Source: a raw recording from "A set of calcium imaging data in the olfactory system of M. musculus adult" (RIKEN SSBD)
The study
Two-photon GCaMP imaging in living adult mice of sensory neurons, their axon terminals in olfactory bulb glomeruli, and mitral/tufted cells, comparing activity during nasal airflow (natural breathing, artificial sniffing or continuous flow) and during odors at several dilutions.

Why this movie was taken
It is one of many trials, not selected for what it shows and possibly uneventful. The mouse is tracheotomized, with artificial sniffing at one cycle per 0.6 s (inferred). GCaMP3 reports calcium in mitral/tufted cells, probably dendrites in glomeruli (inferred). Odor: guaiacol 1:1000 (inferred from the file label), for 12 s; onset was not recorded and is put at about 55 s by inference from other trials. Both panels show the same 489 x 24 µm strip. Top: fluorescence in gray. Bottom: blurred dF/F against the 48-53 s mean; black no change, red +30%, yellow +80%, white +150% or more, blue -25%, cyan -50%. Frames are 0.110 s apart, each the mean of 3 scans, from 48.0 to 75.9 s of an 81 s recording. Motion and bleaching are uncorrected; there are no breathing traces.

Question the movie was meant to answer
Does calcium in the strip change around the odor exposure or with the sniff cycle, and if so where, when and in which direction?

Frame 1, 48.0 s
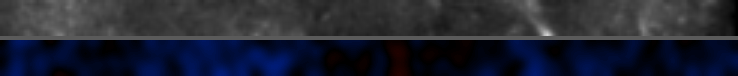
Mitral and tufted cells, the output neurons of the olfactory bulb, are resting here before the estimated odor onset. Each typically sends one primary dendrite into a glomerulus, where its tuft receives glutamate from sensory axons that all express the same odorant receptor. Depolarization and spiking let calcium into these dendrites, and GCaMP3 reports it with a lag of a few hundred milliseconds. Periglomerular and granule cells inhibit the same neurons, so an odor can raise calcium in some glomeruli and lower it in others. Sensory neurons can also respond to airflow itself, so each artificial sniff may drive the bulb without odor; the tracheotomy separates that airflow from the animal's own breathing. Guaiacol will test what odor adds to this rhythm.

The strip holds diffuse labelled neuropil, brighter toward one end and probably made of glomerular tufts, plus a bright oblique process near the other end that is probably a dendrite. Resting GCaMP3 fluorescence reveals this structure, but brightness alone does not indicate activity. Calcium signal lies slightly below the baseline mean across much of the strip, with one small, weak rise near the middle. That could be a low point of the sniff cycle, but a single frame cannot separate it from noise or slight movement.

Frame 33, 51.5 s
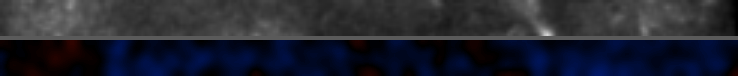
Mitral and tufted cells already follow the sniff rhythm before any odor arrives. In the broad stretch of neuropil next to the brighter end, GCaMP3 signal swings by about 12% every 0.6 s, the artificial sniff interval. The oblique dendrite swings as much, the neuropil beyond it about 6%, and the middle only about 4%, all nearly in phase. In other work, odorless nasal airflow alone paces bulb field potentials and mitral/tufted firing (PMC3027679), probably because sensory neurons respond to air pressure. Apparent sideways shifts in each cycle stay well under 1 µm, but a small rhythmic change in focus could add to the swing, especially in so thin a dendrite.

The brighter neuropil at one end, probably a glomerular tuft, also fires once more strongly. At 51.2 s its calcium reaches about 16% above baseline, against 2-6% on earlier sniffs, and it is back near baseline by 51.5 s while its neighbour rises no more than usual. That suggests a brief spontaneous burst riding on one sniff.

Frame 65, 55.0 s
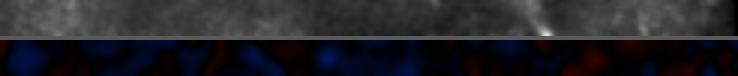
Mitral and tufted cells keep following each sniff, with no sign of guaiacol yet. The low values shared by nearly the whole strip at 52.7 s are a trough of this rhythm: the broad stretch has been about 9% above baseline 0.2 s earlier and is 6% below it now. The oblique dendrite swings in the same way, reading low at 53.9 and 54.5 s and near or above baseline between, so those lows belong to the sniff cycle and need no inhibition of its cell.

The end tuft again gains more than usual on single sniffs, reaching about 14% at 54.3 s and 11% at 54.8 s, and returns near baseline after the second. Spontaneous bursts timed by airflow could do this. The middle changes more slowly, sagging to about 8% below baseline near 52.7 s and recovering by 54.7 s, with little sniff modulation.

At 55.0 s, the estimated onset, the strip sits in another ordinary trough, as expected if no odor-driven calcium has yet reached the indicator.

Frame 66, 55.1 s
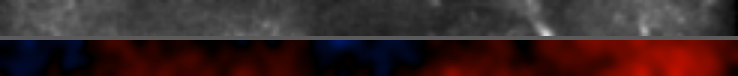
Mitral and tufted cell dendrites in the neuropil beyond the oblique process now show the first rise in calcium that clearly exceeds the earlier sniff peaks. Within 0.11 s this stretch goes from about baseline to a smooth, continuous increase of roughly 15%, and over 20% at its strongest. Weaker rises of 5-8% appear around the oblique dendrite and in the neuropil between the middle and the opposite end. The tuft at that opposite end and part of the middle stay slightly below baseline.

Such a patchy rise suggests synchronous sensory input that differs between glomeruli, depolarizing tufts and admitting calcium through voltage-gated channels and probably NMDA receptors. It comes on the upstroke of a sniff cycle, where an airflow peak was due, but earlier sniffs lifted this stretch by only a few percent. The first guaiacol-laden sniff is therefore the likelier cause, though the onset is only estimated. The oblique dendrite barely moves, which argues against a large sideways shift, and persistence across sniffs would favor odor further.

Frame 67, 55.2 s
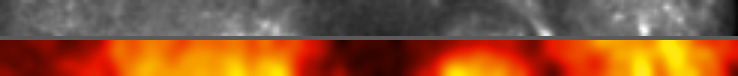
Mitral and tufted cells in at least three glomerular territories now take up calcium together. Within 0.11 s, GCaMP3 signal climbs from about 20% or less to roughly 50-80% above baseline beyond the oblique process, in a rounded patch beside it, and between the middle and the opposite end. The first stretch led; the other two have nearly caught up. Bright spots also sharpen in the raw neuropil, probably active tuft branches.

So steep a shared rise suggests a volley of sensory glutamate driving bursts of spikes, perhaps amplified by coupling among tufts of the same glomerulus. The middle gap stays near baseline and the end tuft rises only weakly, so input is probably selective; the gap may simply contain few active tufts. Because the oblique process stays in place, sideways movement is an unlikely cause. No earlier view showed a rise this large, which favors guaiacol over airflow alone, though persistence remains to be seen.

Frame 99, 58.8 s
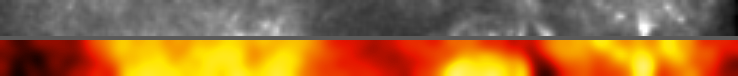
Mitral and tufted cells now answer every sniff with a large calcium peak, riding on a sustained rise of more than 3 s. In the broad stretch, peaks at 55.5, 56.0, 56.6, 57.2, 57.8 and 58.4 s keep the 0.6 s spacing; signal climbs to about 120-130% above baseline and falls to 60-80% between them. That swing of about 50% is some four times the pre-odor one, so each odor-laden sniff probably delivers a fresh glutamate volley. This strengthens the case for guaiacol over airflow alone.

The neuropil beyond the oblique process is highest at 56.0 s, near 130% on average and 150% or more at its brightest, and sags to about 65% in the latest troughs. The broad stretch holds equal peaks at 56.0 and 56.6 s and declines more slowly, as does the rounded patch. Sensory adaptation and periglomerular inhibition probably cause the decline.

The middle gap climbs later, to about 30-45%, with little sniff modulation. The end tuft responds too, peaking at about 54% at 56.0 s and still gaining 30-40% on most later sniffs.

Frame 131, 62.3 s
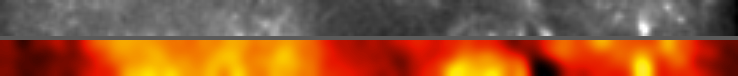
Mitral and tufted cells stay locked to the sniffs through another six cycles while their mean calcium slowly declines. In the broad stretch, peaks ease from about 117% to 110% above baseline and the troughs between them lie at 62-74%. The rounded patch keeps pace, with peaks from about 102% to 90%. The neuropil beyond the oblique process loses more, to peaks near 70%, while one compact process within it, probably a dendrite of a strongly driven cell, still peaks near 100%. Each sniff's peak beyond the dendrite comes about 0.05 s after that of the broad stretch, so sensory input or its processing differs in timing between glomeruli.

Guaiacol is presumably still arriving, so the decline is probably adaptation. Other work places odor adaptation in the sensory neurons (PMC4585128) or in the bulb (PMC8474650), and this movie cannot tell them apart.

The oblique dendrite also swings, from about 5-10% to 25-30%, though glow from active neighbours may raise its values. The end tuft keeps gaining 25-35% on each sniff, while the middle gap wanders between about 25% and 45%.

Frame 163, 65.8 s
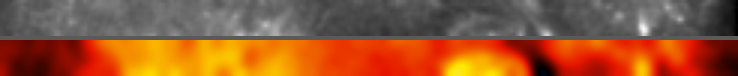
Mitral and tufted cells go on answering each sniff about ten seconds after the rise began, with only a slow decline. Peaks in the broad stretch ease from about 106% to 97% above baseline, over troughs near 60%, and the rounded patch follows in parallel, with peaks of 83-90%. The compact bright process weakens more, from about 95% to 70%, like the neuropil around it. A strong sensory volley on each sniff, set against adaptation and local inhibition, probably maintains this state.

The end tuft swings in the same cycle, reaching about 39% at 63.3 s and 38% at 65.0 s, each within about 0.1 s of a peak in the broad stretch. The two therefore do not oppose each other, and lateral inhibition between them is not needed.

The middle gap behaves differently. It rises to about 43% at 64.6 s, halves to 21% by 65.3 s and is back near 37% at 65.8 s, at a pace unlike the sniffs. Scattered light from active neighbours would carry their rhythm, so the gap probably has slower activity of its own. The oblique dendrite swings between about baseline and 20-28%.

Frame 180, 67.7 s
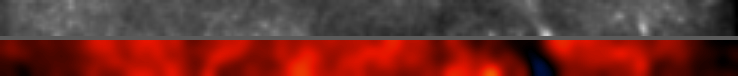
Mitral and tufted cells give their last full guaiacol peaks and then lose most of the response. The broad stretch peaks at about 95% above baseline at 66.1 s and again at 66.8 s, with a trough near 57% between. The rounded patch and the neuropil beyond the oblique process follow in step. The peak at 66.8 s is the twentieth since 55.5 s, and twenty sniffs of 0.6 s make 12 s, the stated exposure.

The next sniff lifts the broad stretch only to about 56% at 67.3 s, so the volley probably carried little odor. By 67.7 s the active territories have sunk to about 20%. A fall of this speed fits calcium clearance read by GCaMP3, which releases calcium with a half-time near 0.13 s at body temperature in vitro (PMC4630588). All territories fall together, as odor removal predicts.

The middle gap, about 45% at 66.2 s, drifts down to about 24% without following the sniffs. The oblique dendrite keeps its own swing, slightly below baseline at 67.1 and 67.7 s but near 20% at 67.3 s.

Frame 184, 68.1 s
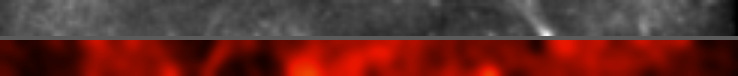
Mitral and tufted cells in the guaiacol-activated territories drift back toward rest, while the oblique dendrite follows the next sniff. The broad stretch eases from about 22% to 13% above baseline, with only a small bump near 67.9 s, and the compact bright process fades to the level of its surroundings. Odor-driven volleys have therefore probably ceased, and calcium clearance with GCaMP3 unbinding leaves a residual signal.

The oblique dendrite, slightly below baseline at 67.8 s, climbs to about 18% by 68.0 s and holds there at 68.1 s. Its previous peak, also near 20%, came at 67.3 s, about one sniff cycle earlier, so this rise continues the dendrite's rhythm and needs no rebound at odor offset. Airflow-driven input could pace it, as could a small sniff-timed focus shift.

The middle gap dips to about 16% and returns to about 23%, so it now holds as much calcium as any of its neighbours.

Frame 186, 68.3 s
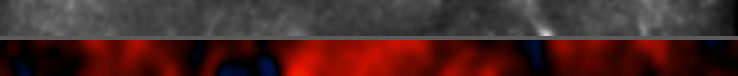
Mitral and tufted cells pass through a trough of the sniff cycle as they continue toward rest. Between 68.1 and 68.3 s the broad stretch slips from about 13% to 6% above baseline, the neuropil beyond the oblique dendrite from 17% to 9%, and the dendrite's tip from 17% to about baseline. This shared fall fits the end of one airflow-driven input, with calcium clearance beneath it, although a slight sniff-timed change in focus could add to it. GCaMP3 itself is quick enough for such a fall.

The middle gap, in contrast, holds near 20-25% without following the sniff. Its signal is probably maintained by something other than the volleys that pace its neighbours.

Two small spots in the broad stretch drop a few percent below baseline at 68.2-68.3 s. They lie where odor-driven signal has decayed furthest, so the ordinary sniff trough is enough to carry them under the mean, and post-odor inhibition is not needed.

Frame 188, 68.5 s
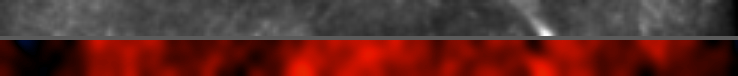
Mitral and tufted cells rise on the next sniff. From 68.3 to 68.5 s the broad stretch recovers from about 6% to 13% above baseline, and the two spots that had fallen below baseline come back with it. Their dip therefore belonged to the sniff cycle. The middle gap stays near 20-23% and barely takes part.

The oblique dendrite gains most: its tip climbs in place from near baseline to about 30%, while the part just behind it rises less, to about 7%. This is its next peak in the 0.6 s rhythm, higher than the one at 68.0-68.1 s. Airflow-driven spiking in its cell could do this, perhaps more freely now that the strongly driven glomeruli around it have fallen silent. The uneven gain along one thin process also fits a small sniff-timed focus shift, and these two causes cannot be separated here.

The end tuft only flickers slightly above baseline.

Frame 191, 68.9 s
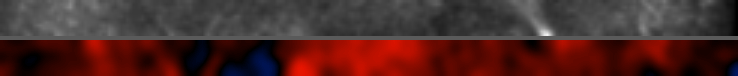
Mitral and tufted cells complete another sniff cycle on a slowly falling background. The broad stretch slips from about 13% at 68.5 s to 4% by 68.9 s, the neuropil beyond the oblique dendrite rises slightly at 68.6-68.7 s before falling to about 9%, and the dendrite's tip drops from nearly 30% to 12%. All of them follow the rhythm seen before and during the odor, so none of these changes calls for renewed guaiacol drive.

Part of the broad stretch again falls below baseline, by up to about 7%, at 68.8-68.9 s, one sniff after the dip at 68.2-68.3 s. The whole stretch reaches its trough at the same moments, so this is the low point of a shared swing rather than separate, sniff-timed inhibition of this part. Airflow-paced input or a rhythmic focus shift could produce that swing.

The middle gap alone keeps a steady residue near 20%, with almost no sniff modulation.

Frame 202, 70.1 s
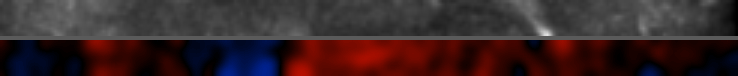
Mitral and tufted cells in the middle gap take up calcium again, so its residual signal is not simply clearing. GCaMP3 signal climbs from about 19% above baseline at 69.3 s to 33% at 69.5 s, up to 46% at its core, then falls to about 15% by 70.1 s. The rise peaks while the neighbouring neuropil is near a sniff trough and stops sharply at this territory's borders, so neither scattered light nor the shared rhythm explains it. A burst of spikes in one group of dendrites, driven spontaneously or by excitation within the bulb, is probable; lingering guaiacol should instead return with each sniff.

Meanwhile the oblique dendrite's tip peaks near 29% at 69.2 and 69.7 s and falls to 6-10% between and after. The broad stretch swings in step, with troughs near 69.4 and 70.1 s. In the last of them part of the stretch averages 8% below baseline, 13% at its lowest, and the end tuft dips slightly. The dips are sniff troughs that deepen as the odor-evoked residue fades.

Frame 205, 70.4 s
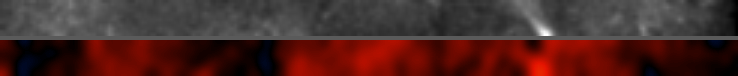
Mitral and tufted cells outside the middle gap rise on the next sniff, while the gap holds at about 15-18% above baseline. The broad stretch goes from baseline at 70.1-70.2 s to about 6-7% at 70.4 s, and its lowest part climbs from 8% below baseline back to it. The neuropil beyond the oblique dendrite gains modestly, from about 3% to 9%, and the end tuft recovers to just above baseline.

The oblique dendrite's tip jumps from about 6% to 26% between 70.2 and 70.3 s and reaches nearly 30% by 70.4 s. It thus repeats the peak it has shown on every sniff, one cycle after that of 69.7 s. Airflow-driven input to its cell could pace this. The process just behind the tip also rises, though only to about 6%, so a sniff-timed focus shift remains possible. Nothing here requires renewed guaiacol input or alternating inhibition.

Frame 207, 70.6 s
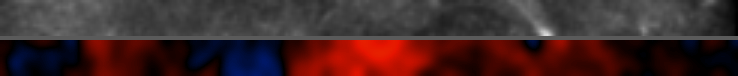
Mitral and tufted cells in the middle gap gain a little calcium while their neighbours enter a sniff trough. GCaMP3 signal in the gap rises from about 18% above baseline at 70.4 s to 25% at 70.6 s, a weaker rise than that of 69.5 s. Both came as the neighbours were falling, so the gap is probably driven by activity within the bulb rather than by the airflow volleys that pace the rest of the strip.

The broad stretch falls from about 7% to baseline, and its lowest part reaches 7% below it on average. These falls have accompanied every sniff, whether or not the gap was rising, so lateral inhibition from the gap is not needed.

The oblique dendrite's tip falls in place from about 29% to 10%, and the end tuft slips slightly below baseline. GCaMP3 can decay this quickly, so the tip may report the end of one airflow-driven burst, though a rhythmic focus shift could contribute.

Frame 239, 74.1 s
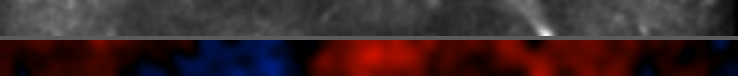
Mitral and tufted cells in the middle gap lose their residual calcium in slow, irregular steps. GCaMP3 signal stays near 25% above baseline until 71.1 s, sinks to 10% by 71.9 s, climbs to 30% at 72.5 s, sinks to about 7% at 73.7-73.9 s and regains 17% by 74.1 s. Clearance alone cannot produce these recoveries, and they ignore the sniff rhythm. Slow spontaneous or recurrent excitation probably tops up the decay; guaiacol lingering in the nose should recur with each sniff.

The oblique dendrite's tip completes six regular cycles, swinging from about 1-6% to 23-26%. The neuropil beyond it swings more weakly between about baseline and 9%, and the broad stretch around baseline by about 7%.

Part of the broad stretch now rides below baseline, between 0 and about 10% down within each sniff and about 5% down on average. This slow displacement is separate from the sniff rhythm. Lasting suppression or a slow change in focus could cause it; bleaching is less likely, because other parts of the strip remain at or above their baseline.

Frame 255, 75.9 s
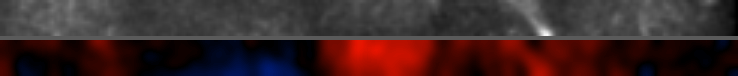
Mitral and tufted cells in the middle gap lose and then regain calcium nearly nine seconds after the estimated odor offset. GCaMP3 signal falls from about 18% above baseline at 74.2 s to 5-6% at 74.7-74.9 s, then climbs in steps to about 22% at 75.9 s, 30% at its core. Passive clearance cannot produce this. A rise over nearly two sniffs, without a peak on each, suggests slow spontaneous or recurrent excitation rather than odor-laden volleys.

The oblique dendrite's tip continues its sniff cycle, from about 1-2% at 74.3, 74.9 and 75.6 s to 23-24% between, and the neuropil beyond it follows weakly. This persistent rhythm fits airflow-driven input, although a sniff-timed focus shift could still contribute.

Part of the broad stretch stays roughly 3-11% below baseline throughout the cycle, so its displacement lasts. Lasting inhibition, reduced airflow-driven input or slow focus drift could explain it, while the end tuft, close to its own baseline, argues against general bleaching.

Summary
Mitral and tufted cells receive glutamate from sensory axons in glomeruli, and local interneurons shape their output. GCaMP3 reports the resulting calcium with a lag. Before odor the cells already followed the 0.6 s sniffs: calcium swung by about 12% in the broad stretch and oblique dendrite, and by 4-8% elsewhere. From 55.1 s, within about 0.4 s, signal rose steeply in the broad stretch, the rounded patch and the neuropil beyond the dendrite. It then peaked on each of twenty sniffs until 66.8 s. Broad-stretch peaks fell from about 130% to 95% above baseline, probably through adaptation, over troughs of 50-80%. The end tuft and oblique dendrite rose less. By 67.7 s the active territories had fallen together to about 20%.

Afterwards the sniff rhythm continued at low amplitude. The middle gap kept a slow, irregular residue of about 5-33% that ignored the sniffs, and part of the broad stretch settled about 5% below baseline.

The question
Calcium rises around the inferred odor exposure, strongly in three territories and weakly elsewhere, and falls after twenty sniff peaks, which matches 12 s. Three other guaiacol trials at this site repeat the pattern, so guaiacol is the likely cause, although there is no airflow-only trial. No territory falls clearly during odor. The only lasting decrease, in part of the broad stretch after odor, is small.

Calcium also changes with the sniff cycle before, during and after odor. In the broad stretch, guaiacol raises the swing from about 12% to 47%; afterwards it is about 7%. Odorless airflow is known to pace mitral/tufted cells (PMC3027679), so the pre-odor swing probably includes airflow responses. Without a breathing trace or motion correction, rhythmic focus shifts may contribute, but differences between territories and the fourfold growth with odor argue that calcium dominates in the broad stretch.

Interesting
1. The middle gap climbs late, shows little sniff-locking and keeps its calcium after its neighbours fall. All four trials show this, so it is fairly certain. Slow excitation within the bulb, release from inhibition or dendrites outside glomeruli could explain it. Lingering odor is less likely, because it should return with each sniff. Imaging sensory terminals and a structural marker together with these dendrites would test it.

2. The neuropil beyond the dendrite loses over half its mean response during odor, while the broad stretch and rounded patch lose about a quarter. On established sniffs its peaks also come about 0.05 s after those of the broad stretch. Both differences recur in all four trials. Receptor-specific adaptation, input timing or presynaptic inhibition could cause them; comparing sensory terminals with mitral/tufted cells across dilutions would show where they begin.

3. The oblique dendrite swings with every sniff, and its tip sits about 10-15% higher after odor, with a larger swing, in all four trials. Lasting excitation of its cell is possible. Confidence in the cause is low, because a thin process is sensitive to focus. Stopping the sniffs briefly, with a calcium-insensitive reference, would separate the two. The small lasting drop in the broad stretch did not recur clearly in the other trials, so focus drift is at least as likely there as inhibition.

